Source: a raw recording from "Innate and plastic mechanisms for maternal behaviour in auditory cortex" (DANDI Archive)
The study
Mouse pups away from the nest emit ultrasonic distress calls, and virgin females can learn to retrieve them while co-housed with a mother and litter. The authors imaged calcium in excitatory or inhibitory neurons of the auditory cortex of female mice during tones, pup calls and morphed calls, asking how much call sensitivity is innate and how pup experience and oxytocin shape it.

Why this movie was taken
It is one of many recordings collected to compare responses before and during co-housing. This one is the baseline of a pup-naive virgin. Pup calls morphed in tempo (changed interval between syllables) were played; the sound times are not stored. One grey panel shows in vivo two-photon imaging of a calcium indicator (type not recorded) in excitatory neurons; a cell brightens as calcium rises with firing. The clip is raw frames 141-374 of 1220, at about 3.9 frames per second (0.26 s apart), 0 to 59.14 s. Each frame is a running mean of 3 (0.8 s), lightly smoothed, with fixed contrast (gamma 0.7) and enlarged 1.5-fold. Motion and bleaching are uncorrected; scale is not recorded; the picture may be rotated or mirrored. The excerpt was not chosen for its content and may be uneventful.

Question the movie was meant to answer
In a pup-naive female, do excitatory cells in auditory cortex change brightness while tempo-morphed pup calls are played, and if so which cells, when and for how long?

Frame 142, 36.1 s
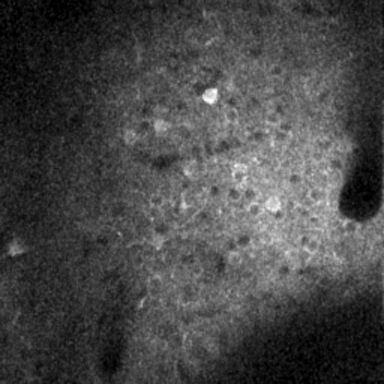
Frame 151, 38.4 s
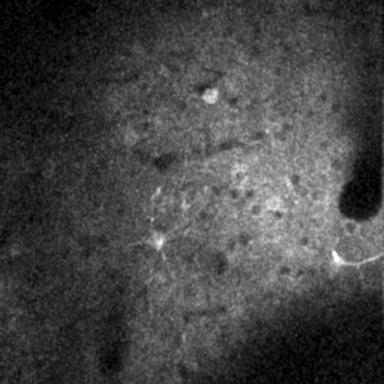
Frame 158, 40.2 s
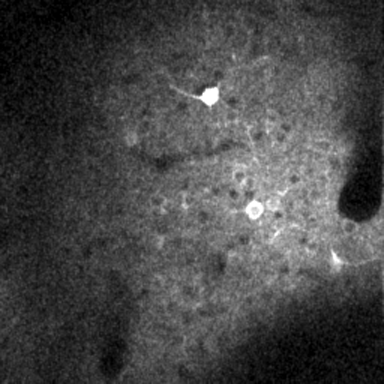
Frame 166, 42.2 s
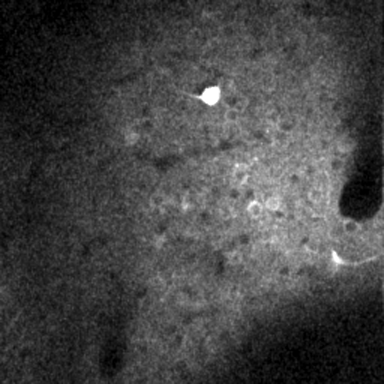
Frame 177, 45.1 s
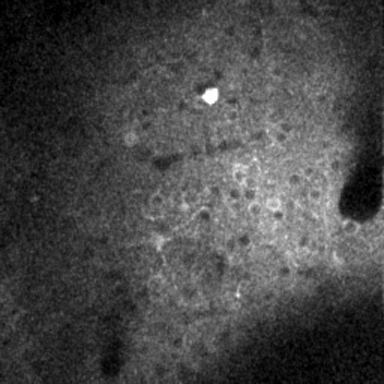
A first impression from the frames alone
Two separated excitatory neurons begin large bursts in the same sampled interval. Seen: both cells start rising at 39.9 s and are very bright by 40.2 s. The ringed soma and dark discs touching the ring cell barely change, so a focus shift is a poor explanation. It is the largest somatic event of the clip and the ring cell's only one. The summary records a second near-coincidence in another recording of this field. Inference: the cells may share an input, possibly sound, or belong to a small ensemble inside an otherwise silent population. The vessel-side cell also fires alone (33.5 s), so the link is not obligatory. The three-frame mean hides which cell leads.

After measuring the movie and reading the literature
Two separated neurons burst together, chance not excluded
In one pup-naive mouse, two well-separated auditory-cortex neurons began large bursts in the same quarter-second once, and about half a second apart in a second recording, but each also fired without the other and a repeat of this kind is expected by chance somewhere in the field about half the time.

The tests of a link between these two cells came out weak or could not be run. In the second recording the pair does not coincide at the original same-frame precision, only within about half a second. With the pair fixed in advance, that repeat has p = 0.065, or 0.113 if both detected ring events count. At this tolerance, at least one of 102 site pairs would coincide in both recordings by chance in 48% of shuffles. Sound times are not stored, so the role of pup calls cannot be tested.

What is seen is nevertheless real. At 39.9 s a ring-shaped excitatory cell, otherwise quiet for the minute, and a cell beside a vessel about 122 display pixels away brighten together, and dendrites appear with each soma. Undoing the 3-frame average on unsaturated pixels leaves both starting in the same raw frame, at most about 0.26 s apart, with no leader resolvable. The neighbouring ringed soma and a control patch do not follow, image shift and correlation are ordinary, and the rest of the field is unremarkable. Averaging blurs timing by a frame but cannot create two bursts; clipping hides only the peaks. The first reader's "otherwise silent population" is wrong: 58 local events, some in processes, occur in the minute.

In the second recording of the same mouse and field, the ring cell's only large burst starts at about 44.5 s and the vessel-side cell's at about 44.0 s. Over both recordings, 2 of 2 large ring bursts have a partner within half a second, but only 2 of 6 vessel-side bursts do. Small ring rises at 6.7 and 9 s have no detected vessel-side burst. The rises also differ: sharp in one cell, gradual in the other.

The uncorrected shuffle for this pair in both movies gives p = 0.008, and correlation of rises within each gives 0.03 and 0.06. But the pair was chosen because it coincided. I therefore put chance overlap at about 55% and loose shared drive, sound included, at about 40%. A synaptic link is unsupported at 3.9 Hz. Population events show no regular rhythm in five movies, a test without positive control. The co-housed recording could not be matched.

The source paper was not accessible. The nearest paper opened, PMC6968873, already reports small sets of auditory-cortex cells that stay correlated across days. What remains new is one pair in one mouse with two joint bursts, not shown to exceed chance. The full recordings and the playback log would decide it.

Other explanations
1. Loose shared input or brain state, about 40% including sound. For: 2 of 2 large ring bursts accompanied within 0.5 s, uncorrected joint p 0.008. Against: 4 of 6 vessel-side bursts are without the ring cell; second coincidence is offset by about 0.5 s, with a sharp vessel rise and a gradual ring rise; selection-corrected 48%.
2. Sound-evoked joint response (part of rival 1, perhaps 15%). For: calls were played. Not testable: no sound times; no periodicity in population events in any of 5 movies (p 0.33-0.89), but without positive control and sounds need not be regular.
3. Direct synaptic link or fixed two-cell ensemble, at most 3%. For: vessel leads in the second movie. Against: same raw frame in the first, unpaired bursts, 3.9 Hz sampling far too slow.
4. Focus, motion, crosstalk or processing artefact, at most 2%. Against: steady ringed soma, ordinary shift and correlation, distance, dendrites lighting with each soma, different decays. Motion exists elsewhere (10-12 s in the main movie, 32-42 s in rec_15980919). In rec_15980919 image correlation falls to about 0.80-0.83 from about 46.1 s, after the paired onsets, at which it was 0.95-0.96.
Projection, averaging, excerpting: single plane, no projection. The 3-frame mean can blur onset by one frame but cannot create two bursts, and inversion still gives the same raw frame. The fixed contrast clips peaks only. The 1-minute excerpt gives very few events and can make a chance overlap look special; this is the main weakness.

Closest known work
Nearest opened: PMC6968873 (passages), two-photon GCaMP6s of spontaneous activity in awake mouse auditory cortex: correlated modules, and a small fraction of cells keeping strong correlations over days. Same: subsets of auditory-cortex cells co-active across sessions. Differs: weeks of data, many cells, no pup calls. What is left as new: only that one pair in one pup-naive female had two joint bursts, which is not shown to exceed chance.
PMC7459331 (passages opened): rare bursting layer 2/3 cells after sound training, such bursts largely absent in untrained mice. Differs: known sound times and trained animals; here the sound times are unknown, so no contradiction follows.
PMC10372447 (passages opened): layer 5 correlation clusters under known sounds. Differs in layer, sensor, analysis.
PMC8387235 (passages opened): co-housed virgins, auditory-cortex photometry and units; no pair imaging seen in those passages.
Not opened, abstracts only: PMC12685297 and PMC6737089, PMC5830453.

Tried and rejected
Drift, focus, duplicate frames and saturation: only saturation matters, and it hides peaks, not onsets.
Inverting the 3-frame mean to find a leader: not resolvable in the main movie; vessel leads by about 0.5 s in rec_15980919, although small early ring rises there are near the noise.
Field-wide flash at 40 s: rejected.
Stimulus periodicity: none in any of 5 movies, no positive control.
Window test: in rec_15980919 the pair fails at 0 and 1 frames and coincides from 2 frames up.
The joint p of 0.008 as evidence: rejected as decisive after search correction.
The 6.7 s ring event in rec_15980919, with a small vessel-side rise below detection: not counted as a coincidence, since a bright process contributes and a control patch also rises.
rec_15980938: cells not matched.

